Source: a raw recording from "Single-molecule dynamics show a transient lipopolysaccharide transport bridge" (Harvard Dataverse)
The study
The authors label one subunit of the machine at a time (LptA, B, C, D or E) and film single molecules in bacteria, inferred to be live Escherichia coli. By general knowledge, these proteins carry LPS from the inner to the outer membrane. Fast recordings (0.1 s per frame) serve tracking; slower ones (0.5-1.3 s) serve spot lifetimes.

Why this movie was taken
It is one of several untreated LptA recordings for spot lifetimes. Grey is fluorescently labelled LptA, the periplasmic subunit (tag and dye unknown). TIRF lights only the cell side next to the coverslip; cell outlines are not shown. There is one channel, one panel and no stimulus. The movie has 150 frames, 0.50 s apart (0 to 74.8 s), the start of a 400-frame, 200 s recording. It is a spot-rich 30.7 µm crop, enlarged to 0.080 µm per pixel, lightly smoothed, with a static background subtracted and fixed contrast; the brightest objects saturate. Bleaching and drift are not corrected. Spots are diffraction-limited and may also vanish by bleaching, blinking or leaving the lit zone; some may be dye on the glass. Brightness and counts are not comparable between movies.

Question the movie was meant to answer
How long do individual LptA spots remain visible in untreated cells, and how do they behave while visible?

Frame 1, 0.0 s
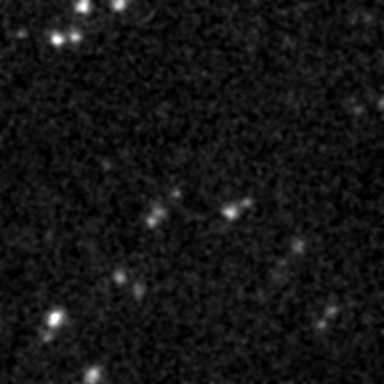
LptA is the periplasmic link in the machine that carries LPS to the cell surface. From other work, the inner-membrane ATPase LptB2FG, with LptC, extracts LPS and pushes it into a bridge of LptA β-jellyrolls, number unknown, which delivers it to LptD/E in the outer membrane (PMC5575297). A bridge must be anchored at both membranes, so an LptA molecule within one should be nearly immobile, whereas free LptA should roam the periplasm too fast to form a sharp spot in a slow recording. The movie therefore favours held molecules, and asks how long each stays before it is released or its dye fails.

At the start, these presumably growing, untreated cells show about twenty discrete LptA spots, so the visible labelled molecules are sparse. Several lie about 1–2 µm apart in pairs or short rows, close enough to share a rod-shaped cell, though no outlines confirm this. Compact spots fit LptA held in bridges, but one frame cannot show immobility. A fainter, elongated spot could be a moving molecule or two unresolved ones. The few brightest may hold several labelled LptA copies, as a multi-subunit bridge could, or be dye on the glass; brightness alone cannot decide.

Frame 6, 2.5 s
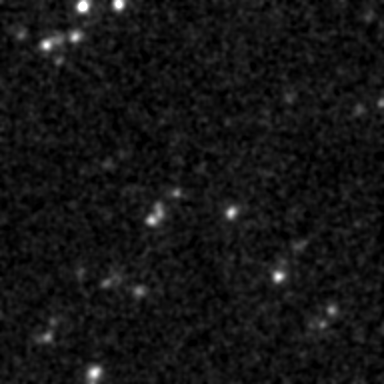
LptA appears to exist in two states here: held at fixed sites for seconds, and moving. At many sites it stays put throughout the 2.5 s, including the brightest spots, as expected for LptA held between the membranes, though dye on the glass would look the same. One molecule appears abruptly by 0.5 s where there had been only a faint haze, then holds its position, consistent with diffusing LptA being captured into a bridge, or with a dye recovering from a dark state.

Other spots are lost. A bright one dims over about 1–2.5 s almost to background without moving, which favours several labelled copies bleaching or leaving over one molecule switching off. Another spot fades beside a stable neighbour by 2 s.

In one cluster, signal shifts by about 1 µm, smears at 2 s, then sharpens elsewhere. This suggests LptA roaming and pausing, or different molecules taking turns at nearby sites.

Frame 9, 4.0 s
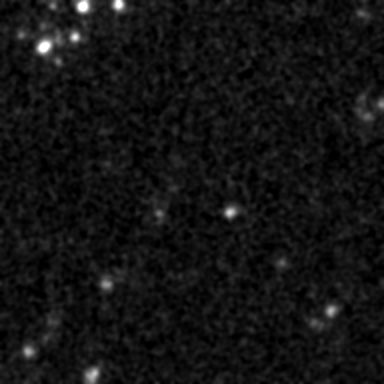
LptA is leaving some sites within a frame or two while others keep theirs, so the held molecules do not share one short lifetime. One bright spot holds still through 3.0 s, then is gone by 3.5 s. The faint spot left about 1 µm away was already there, so this is probably a single-step loss by release or bleaching rather than a hop. In the mid-field cluster, the brighter member of a close pair and a nearby spot also vanish by 4.0 s.

One site dims at 3.0–3.5 s and recovers in place, so dimming is not necessarily departure; this weakens my earlier inference that gradual fading means several copies.

Elsewhere a spot brightens steadily and shifts by roughly 0.2 µm, as if another labelled LptA joined within the resolution limit. A molecule seen only at 3.0 s may be a brief pause or a blink. Another spot is replaced by one nearly 2 µm away, which could be LptA released and recaptured or a different molecule.

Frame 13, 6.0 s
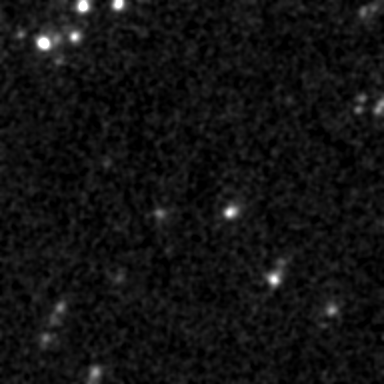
LptA sites keep filling and emptying independently, and the clearest event is an arrival. Between 5.5 and 6.0 s a bright LptA spot appears about 1.5 µm from a faint one that keeps its place, so the newcomer is not that molecule hopping. It settles about 0.5 µm from where a molecule was lost at 3.5 s. Weak, stretched signal lay nearby just beforehand, which fits roaming LptA being captured, though a dye leaving its dark state would look similar.

Elsewhere LptA is lost. The lower-left spot that sharpened at 4.0 s is gone by 4.5 s, too brief to call a hold; another molecule disappears by 6.0 s after about 3 s, leaving only a faint spot about 1 µm away. Near the first loss, weak signals sharpen into a row about 3 µm long, plausibly several pausing sites along one cell.

The brightest clustered spot moves about 0.3 µm by 5.0 s and then stops, while its neighbours stay put, ruling out drift. This suggests LptA repositioning locally, or a changing balance between unresolved molecules, and makes a single fixed dye on the glass less likely there.

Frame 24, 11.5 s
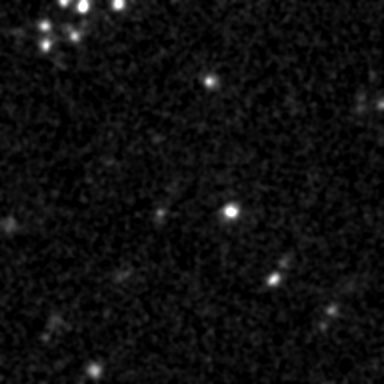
LptA is probably switching between brief pauses and longer holds. Beside one persistent faint molecule, a streak at 7.0 s gives way by 8.0 s to two spots about 2 and 6 µm away. The nearer is missing at 9.0 s, returns to nearly the same place at 9.5 s, and is gone by 10.0 s; at 10.5 s a streak again leads from that side to the faint molecule. Mobile LptA revisiting a preferred docking point would explain this, but so would blinking of a molecule that stays put. The farther spot only dips toward background at 9.0 s and remains faintly in place through 11.5 s, so it behaves as a dim held molecule rather than a visitor.

A bright molecule appears at 10.0 s, far from any visible neighbour, and is still there at 11.5 s, consistent with capture from unseen diffusing LptA or a dye recovering. Several older sites hold throughout, though the central one dims at 8.0 s and recovers in place.

The brightest clustered spot dims by 8.0 s, and two sites about 1.5 µm apart are resolved by 9.5 s, favouring several molecules trading occupancy there. The 3 µm row disperses, supporting only transient pausing.

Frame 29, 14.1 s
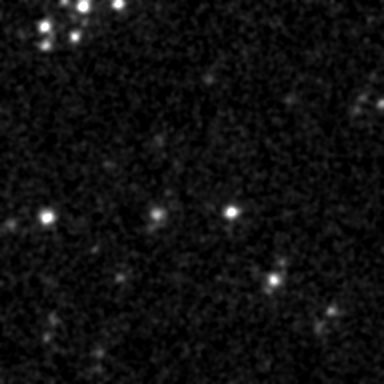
LptA is again captured abruptly at one site while another site loses it gradually. At the left, a molecule absent at 13.1 s shows at moderate brightness at 13.6 s and is among the brightest spots by 14.1 s, about 3 µm from a faint neighbour that stays put. The weaker first frame fits a molecule held for only part of that exposure, although a recovering dye or two successive arrivals would look similar.

The isolated 10.0 s arrival dims over several frames from 12.0 s, in nearly the same place, and is faint by 13.6 s. A single release should be sharper, so stepwise bleaching, several copies or drift out of the lit zone are all possible.

The persistent faint mid-field molecule loses its hold: it smears at 12.0–13.1 s, a weak spot sits about 1 µm away at 13.6 s, and by 14.1 s a brighter spot occupies the original place, consistent with roaming followed by a pause or with a different molecule docking. Another molecule, present since the start near the bottom edge, lasts to 13.6 s, then gives way to weak, stretched signal, suggesting release into diffusion. The central spot and top cluster keep their sites.

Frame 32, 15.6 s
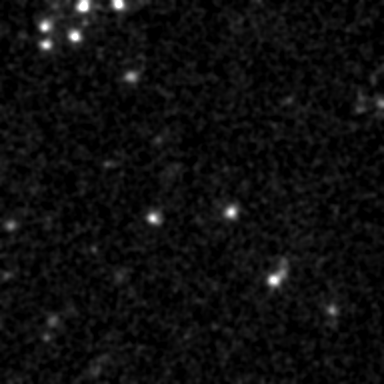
At one site LptA now goes through a complete visit: the molecule that arrived at 13.6 s stays at full strength through 14.6 s, drops to a fainter spot in the same place at 15.1 s, and is gone by 15.6 s. About 2 s of stillness with abrupt ends fits brief capture and release, though bleaching or blinking could end it the same way. Its faint neighbour persists.

At the mid-field site that refilled at 14.1 s, about 6 µm from the central spot, LptA smears at 15.1 s, then sharpens by 15.6 s about 0.5 µm from where it had paused, while the central spot stays put. This supports the roam-and-pause reading, since a blinking fixed dye should not smear.

A new molecule brightens by 15.6 s where there was only faint haze, probably another capture. It lies about 13 µm from the one just lost, too far to be that molecule moving within an ordinary cell.

In the top cluster, one LptA spot dims, spreads at 15.1 s and recovers in place, so a stretched frame need not mean departure.

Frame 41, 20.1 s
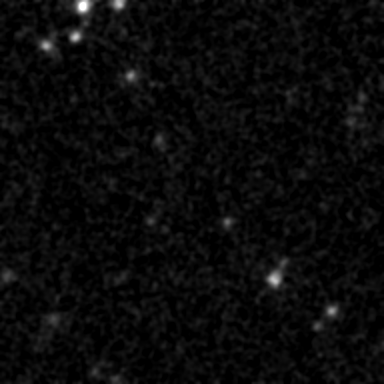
LptA is mostly being lost from its sites over this interval, and the losses look different. In the top cluster, one member of the pair about 1.5 µm apart disappears between 16.1 and 16.6 s while its neighbour keeps its place, showing that the two sites empty independently. Of two bright mid-field spots about 6 µm apart, one dims and spreads before vanishing by 18.6 s. The other is the central spot, in place since the start: it flickers, is bright at 18.6 s, drops by about half at 19.1 s and is gone by 19.6 s. Its stay of at least 19 s is long, and a faint spot lies about 0.8 µm away at 20.1 s. Either loss could be release into diffusion or bleaching that leaves a weaker neighbour visible.

Capture continues near the lower-right molecule: weak, stretched signal at 17.1–17.6 s becomes a compact spot about 1.5 µm away by 18.1 s and remains to 20.1 s. A spot occupied that same place until 13.6 s, so LptA may be docking again at a reused site, or the same dye recovering. Losses outnumbering gains is consistent with uncorrected bleaching, so it need not mean bridges are dismantling.

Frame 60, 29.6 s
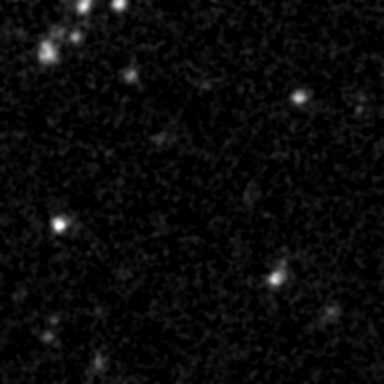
One bright LptA molecule probably alternates between holding and roaming within a single cell. Weak lobes at 22.1 s condense by 22.6 s into a bright spot about 2 µm from a faint molecule that has kept its place since 15.6 s. It holds for about 2 s. At 25.1 s there are two dimmer lobes about 1 µm apart, as if it split that exposure between two positions. It is compact again by 26.1 s, about 3.1 µm from its start, and holds to 28.1 s. In the next three frames a broad, dimmer spot lies successively nearer the top cluster, in steps of roughly 1 µm, and by 29.6 s it reaches a cluster site about 3 µm away, perhaps for recapture. The still neighbour rules out drift, and a dye fixed on the glass would not move, though several molecules taking turns could mimic the path.

Another LptA holds in mid-field from 21.6 to 25.1 s and is lost by 25.6 s. At right, LptA holds from 26.1 to 28.1 s, then sharpens about 0.9 µm away by 29.1 s. The lower-right pair persists to 29.1 s, then blurs, suggesting release. A bright arrival at left at 29.6 s shows unbleached LptA still being captured.

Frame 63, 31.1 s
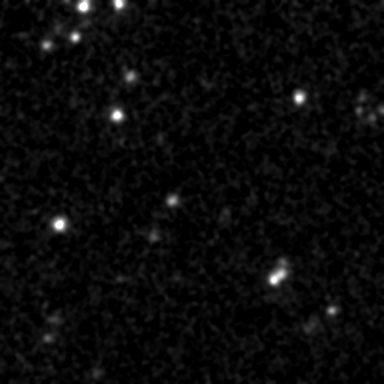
LptA now looks as if it is escaping from one site while another fills. In the top cluster, the broad bright signal at 29.6 s gives way by 30.1 s to a compact, fainter spot that remains, plus weaker spots about 2 and 4 µm away, roughly in line. Only the farther one persists at 30.6 s, and it is gone by 31.1 s. This fits a mobile LptA running along one cell past a held molecule, so the recapture I suggested at 29.6 s was at most a very brief pause.

Elsewhere, a bright LptA spot appears at full strength by 30.1 s, about 3.3 µm from a still neighbour, and holds through 31.1 s, consistent with capture or dye recovery. The 29.6 s arrival at left also stays put.

At lower right, the blurred LptA signal becomes two-lobed, then compact by 30.6 s, suggesting that release there was followed by renewed pausing. In mid-field, a further spot appears only at 31.1 s, too recent to call a hold.

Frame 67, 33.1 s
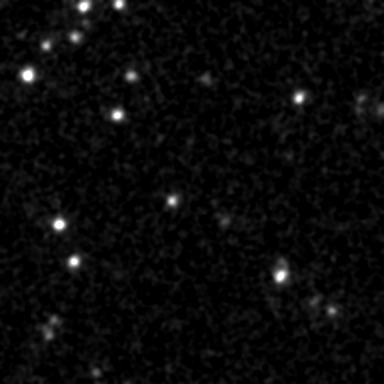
LptA is captured at two further sites while the recent arrivals stay held. Near the top cluster, where nothing was visible at 31.1 s, a molecule shows at moderate brightness by 31.6 s, is bright by 32.1 s and remains through 33.1 s. A second appears at 32.6 s, about 3 µm from the left-hand molecule that arrived at 29.6 s, which has now held for at least 3.5 s. Diffusing LptA docking would explain both, as would dyes recovering. A weak spot about 3 µm from the central one is gone by 32.1 s, probably a brief pause.

In the bright lower group, one lobe fades and the signal becomes compact by 33.1 s about 0.5 µm away, suggesting a molecule left or shifted.

Most spots broaden together at 31.6–32.1 s and then sharpen in place, which points to focus rather than LptA; some earlier dim-spread-recover episodes may therefore not have been molecular motion.

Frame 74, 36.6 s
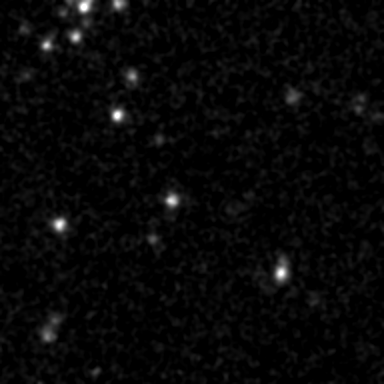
Captured LptA shows very different hold times here. The molecule that docked at 32.6 s is still bright at 33.1 s, weakens at 33.6 s and is gone by 34.1 s, a visit of about 1 s. Its neighbour 3 µm away, the 29.6 s arrival, holds its site for at least 7 s; its dimming and spreading at 34.1 s reverses while other spots stay sharp, so focus does not explain that episode. The 30.1 s arrival also persists.

The bright molecule beside the top cluster, probably the 31.6 s arrival, is steady through 34.1 s, sharply dimmer by 35.1 s, then fades in place to almost nothing. That sequence suggests several labelled copies leaving or bleaching in turn.

By contrast, the isolated right-hand molecule stays compact to 35.6 s, then weakens and spreads, shifting about 0.5 µm by 36.6 s, which looks more like release into diffusion. At lower right, the brighter member of the pair, in place since the start apart from a brief displacement near 30 s, smears and is lost by 36.1 s. That site was therefore occupied for about 35 s, by one molecule or by several in succession.

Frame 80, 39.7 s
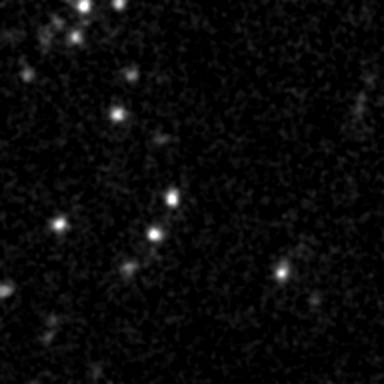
LptA is captured at one site while another site releases it. In the upper-left cluster, LptA that had occupied one place since 2.5 s is still there at 38.7 s. At 39.2 s a spot appears about 1.5 µm away instead, and by 39.7 s only weak, spread signal remains across both positions. Its neighbour stays sharp, so focus is not the cause, and release into diffusion explains this better than bleaching. Just below the cluster, the molecule almost lost at 36.6 s regains about half its former brightness in place by 39.7 s, so its fading did not mark departure.

About 3 µm from the central molecule, a faint LptA signal blurs by 37.7 s. A compact spot then forms roughly 0.4 µm away by 38.2 s, brightens by 38.7 s and holds, probably a capture. The central molecule itself brightens at 39.2 s and is elongated at 39.7 s, as if a second LptA had joined about 0.7 µm away. Stretched signal 3.5 µm from the new capture by 39.2 s suggests another, less firmly held molecule.

At far right, LptA pauses from 37.1 to 38.2 s, then becomes a streak about 2 µm long, consistent with renewed roaming. The left-hand 29.6 s arrival stays put, now held about 10 s.

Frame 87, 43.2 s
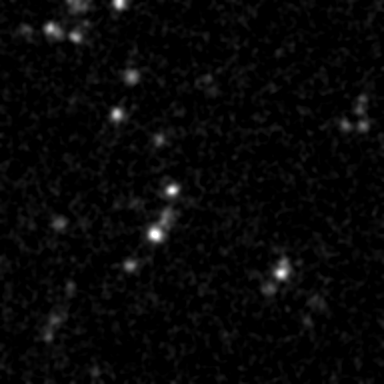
LptA seems to be exchanged at the central site, while one of the oldest spots is lost. The central molecule dims and broadens at 40.2 s, when most spots soften together in a brief focus change, and a sharp spot is about 0.7 µm away by 40.7 s and holds there. The molecule captured at 38.2 s, 3 µm off, does not move. The central signal was brighter and elongated toward the new position just before, and then fell back, so one of two overlapping copies leaving explains this better than one molecule hopping. By 43.2 s stretched signal spans the space between these two sites, probably LptA roaming.

In the top cluster, a saturating spot lit since the start is largely lost between 40.2 and 41.2 s, as another appears about 2 µm away. The newcomer weakens, spreads, and resharpens nearby by 42.7 s beside a steady molecule, consistent with release and repeated pausing, though the old spot could instead be several copies or glass-bound dye bleaching.

The left-hand 29.6 s arrival is bright to 42.2 s and a faint in-place remnant by 42.7 s, about 13 s after docking. Bleaching of one of several copies would explain that remnant better than complete release. At far right, part of the streak condenses by 41.2 s and stays, with another compact spot 1.4 µm away by 43.2 s.

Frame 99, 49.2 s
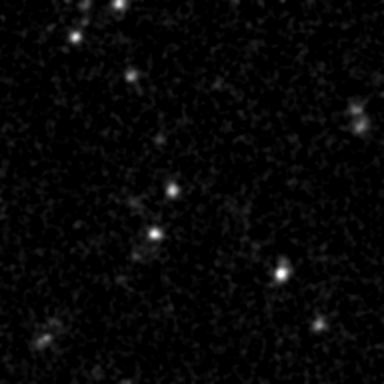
Several long-held LptA molecules are lost here, and the way each goes suggests different causes. The left-hand remnant keeps its place to 46.2 s and is gone by 46.7 s. The 29.6 s arrival therefore ended in two steps over about 17 s; sequential bleaching of two copies fits well. The upper molecule that arrived at 30.1 s stays bright to 47.7 s and is absent at 48.2 s, a hold of about 18 s that could end by single-step bleaching or release. Below the central pair, a held molecule instead gives way by 48.2 s to weak signal that spreads toward its neighbour, favouring escape into diffusion.

At lower right, faint diffuse LptA condenses by 44.7 s, holds about 3 s, then sits roughly 0.6 µm away at 49.2 s, probably capture followed by local repositioning. In mid-field, LptA pauses at 44.2 s, shifts about 1.3 µm as it blurs, and disappears. The two central sites persist.

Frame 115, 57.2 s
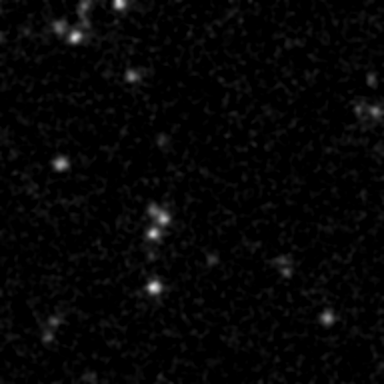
Captured LptA is leaving two long-occupied sites while fresh LptA docks elsewhere. The upper central molecule dims in place by 50.7 s and is gone by 51.7 s, consistent with release or bleaching. The molecule 3.8 µm away keeps its place throughout. Beside it, haze seen at 49.2 s condenses by 50.7 s about 2 µm away and is lost by 53.2 s, probably a brief capture. By 57.2 s a two-lobed signal sits about 1.4 µm from the same holder, suggesting another mobile LptA pausing, and two isolated bright arrivals show that unbleached LptA remains available.

The bright lower site collapses between 51.7 and 53.2 s to a faint two-lobed remnant, so it probably contained several labelled LptA molecules.

At lower right, LptA is absent at 53.2 s but back by 54.7 s, 0.9 µm away, fitting release and recapture or a second molecule. In the top cluster, LptA pauses about 2.5 µm from a held molecule, then appears progressively closer to it by 55.7 s, favouring roaming.

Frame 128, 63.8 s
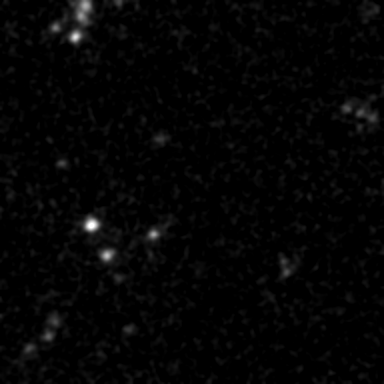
One of the longest clean LptA holds ends here, while other LptA passes through sites quickly. The upper molecule that settled at 15.6 s keeps its brightness and place to 59.7 s, then is absent in the next frame: about 44 s of stillness ended in one step, by bleaching or release.

Beside the central holder, the two-lobed signal rearranges and condenses by 60.2 s into one compact spot about 1.4 µm away, then is lost by 61.2 s, leaving only a faint streak at 61.7 s. The holder itself stays sharp, so this fits roaming LptA that pauses and escapes better than bleaching in place.

A molecule docks to the left by 59.7 s and holds through 63.8 s. About 2.7 µm from it, a spot at half strength at 63.3 s is the brightest in the field at 63.8 s, through capture part-way through an exposure, dye recovery or several copies arriving.

The bright lower spot is gone by 58.2 s, while the isolated left-hand one is bright to 61.2 s, then fades to an in-place remnant, which favours stepwise bleaching. At lower right, LptA disappears by 58.7 s, returns about 0.4 µm away at 60.2 s, and is gone by 61.2 s: either rebinding or blinking.

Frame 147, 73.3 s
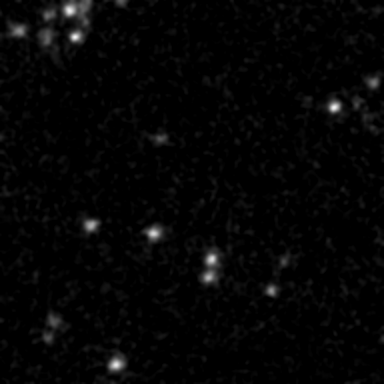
LptA docks at several new sites here, and some keep it for seconds. Two spots about 1.5 µm apart appear between 66.8 and 68.3 s and hold to 73.3 s while their relative brightness shifts. They probably mark two nearby sites, perhaps in one cell. At upper right, the spread signal seen at 63.8 s gives way by 71.8 s to one bright, compact spot, consistent with roaming LptA being captured, and an isolated bottom site fills by 71.8 s.

Beside the central holder, LptA pauses about 2 µm away at 66.8 s, smears outward, and is gone by 71.8 s while the holder stays, suggesting mobile LptA passing a docked molecule.

The brightest molecule of 63.8 s holds about 8 s, then drops sharply in place by 73.3 s; this favours several copies, though recovery remains possible. Its 2.7 µm neighbour fades in place by 70.3 s. In the top cluster, bright LptA seen from 68.3 s sits about 1.2 µm farther away at 73.3 s while the adjacent holder stays, suggesting relocation or exchange.

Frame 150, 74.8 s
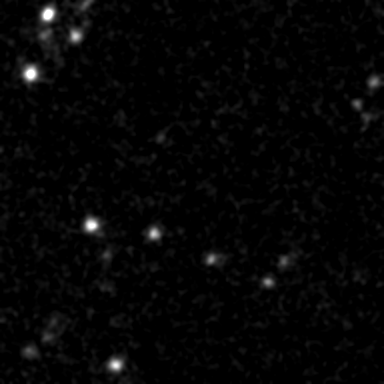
LptA is still being captured, relocated and lost within single frames as the clip ends. Below the top cluster, a site empty at 73.8 s shows half-strength signal at 74.3 s and is saturating by 74.8 s, consistent with docking part-way through an exposure or with dye recovery. In the cluster, one bright LptA vanishes by 73.8 s as another flares 1.7 µm away and holds. The adjacent holder stays put, so a hop is plausible, but faint signal already there allows exchange.

At upper right, the captured LptA dims at 74.3 s and is gone by 74.8 s, a visit of at least 2.5 s. Both members of the 1.5 µm pair weaken, then only the lower disappears, showing that these sites empty independently. At lower right, LptA dims and sharpens about 0.7 µm away, probably local relocation.

The left-hand molecule, probably the 63.8 s arrival, regains its brightness in place, so its 73.3 s dimming no longer supports stepwise loss of copies. The bottom site still holds.

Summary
LptA links the machine that exports LPS. In other work, an LptA bridge connects the inner-membrane extractor (LptB2FG with LptC) to LptD/E in the outer membrane (PMC5575297). LptA here appears to alternate between held and mobile states. Some molecules stay fixed, while smears that sharpen nearby suggest LptA roaming and pausing, as at 15.1–15.6 s and along a path of several micrometres at 22.6–29.6 s.

Capture and loss continued throughout without an obvious change in behaviour, apart from a modest fall in the number of spots that uncorrected bleaching could explain. Arrivals included 13.6, 29.6, 32.6 and 63.3 s, and another site filled at 74.3–74.8 s. Losses varied from abrupt, as at 3.5 and 60.2 s, to stepwise, as at 42.2–46.7 s. One top-cluster site is occupied in every frame, and the central holder keeps its place from 38.2 s to the end. The simplest reading is that sites fill and empty independently from a mobile pool. Bridge docking is inferred, because the partner proteins are not seen, and brief focus changes at 31.6–32.6, 40.2 and 72.8 s make some blurring ambiguous.

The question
The movie answers this partly. LptA visibility ranges widely: about 1 s (32.6–33.6 s), 2 s (13.6–15.1 s), 17 s in two steps (29.6–46.2 s), 18 s (30.1–47.7 s) and 44 s ending in one step (15.6–59.7 s). The central holder lasts at least 37 s and the 63.3 s arrival at least 11 s, both cut off by the end. Among about 100 brighter visits with both ends in view, roughly 60% lasted 2 s or less and about one in eight exceeded 10 s. One site lasts the whole clip, although occupancy by one molecule is unproven and it could be dye on the glass.

While visible, most spots stay still; some dim and recover, relocate by 0.4–1 µm, or smear before loss. Because many spots outlast 10 s in the same light, bleaching alone is an unlikely cause of most 1–2 s visits, but blinking and brief pauses of mobile LptA remain possible. Spots present at either end have truncated lifetimes, and bright sites may be refilled unseen. No true binding time follows.

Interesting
1. LptA sometimes leaves one position and sharpens elsewhere while neighbours stay put (25.1–29.6 s). It could be rebinding at neighbouring machines. Confidence is moderate for motion, low for identity: the apparent shift at 40.2–40.7 s is better explained by two overlapping copies, one of which left. Faster tracking with sparser labelling, cell outlines and labelled LptB or LptD would test this.

2. LptA returns to vacated positions. About a quarter of longer arrivals (25 of 91) lie within 0.24 µm of a site that had emptied, against two or three expected for positions displaced by 0.6–1.5 µm, and a second untreated LptA recording shows the same excess. This could reflect reused docking partners, but dyes blinking and faint spots hovering near the visible limit contribute. Confidence is high for the recurrence, low for its cause. Labelled LptD or two-colour LptA would decide.

3. Some bright spots fade in steps in place (29.6 s arrival; 51.7–53.2 s collapse), perhaps because one site holds several labelled LptA copies. Confidence is low, since the dimming at 36.6 s partly reversed, that at 73.3 s reversed by 74.8 s, and bright spots saturate. Unsaturated step counting against a monomeric control, or two-colour LptA labelling, would test it.

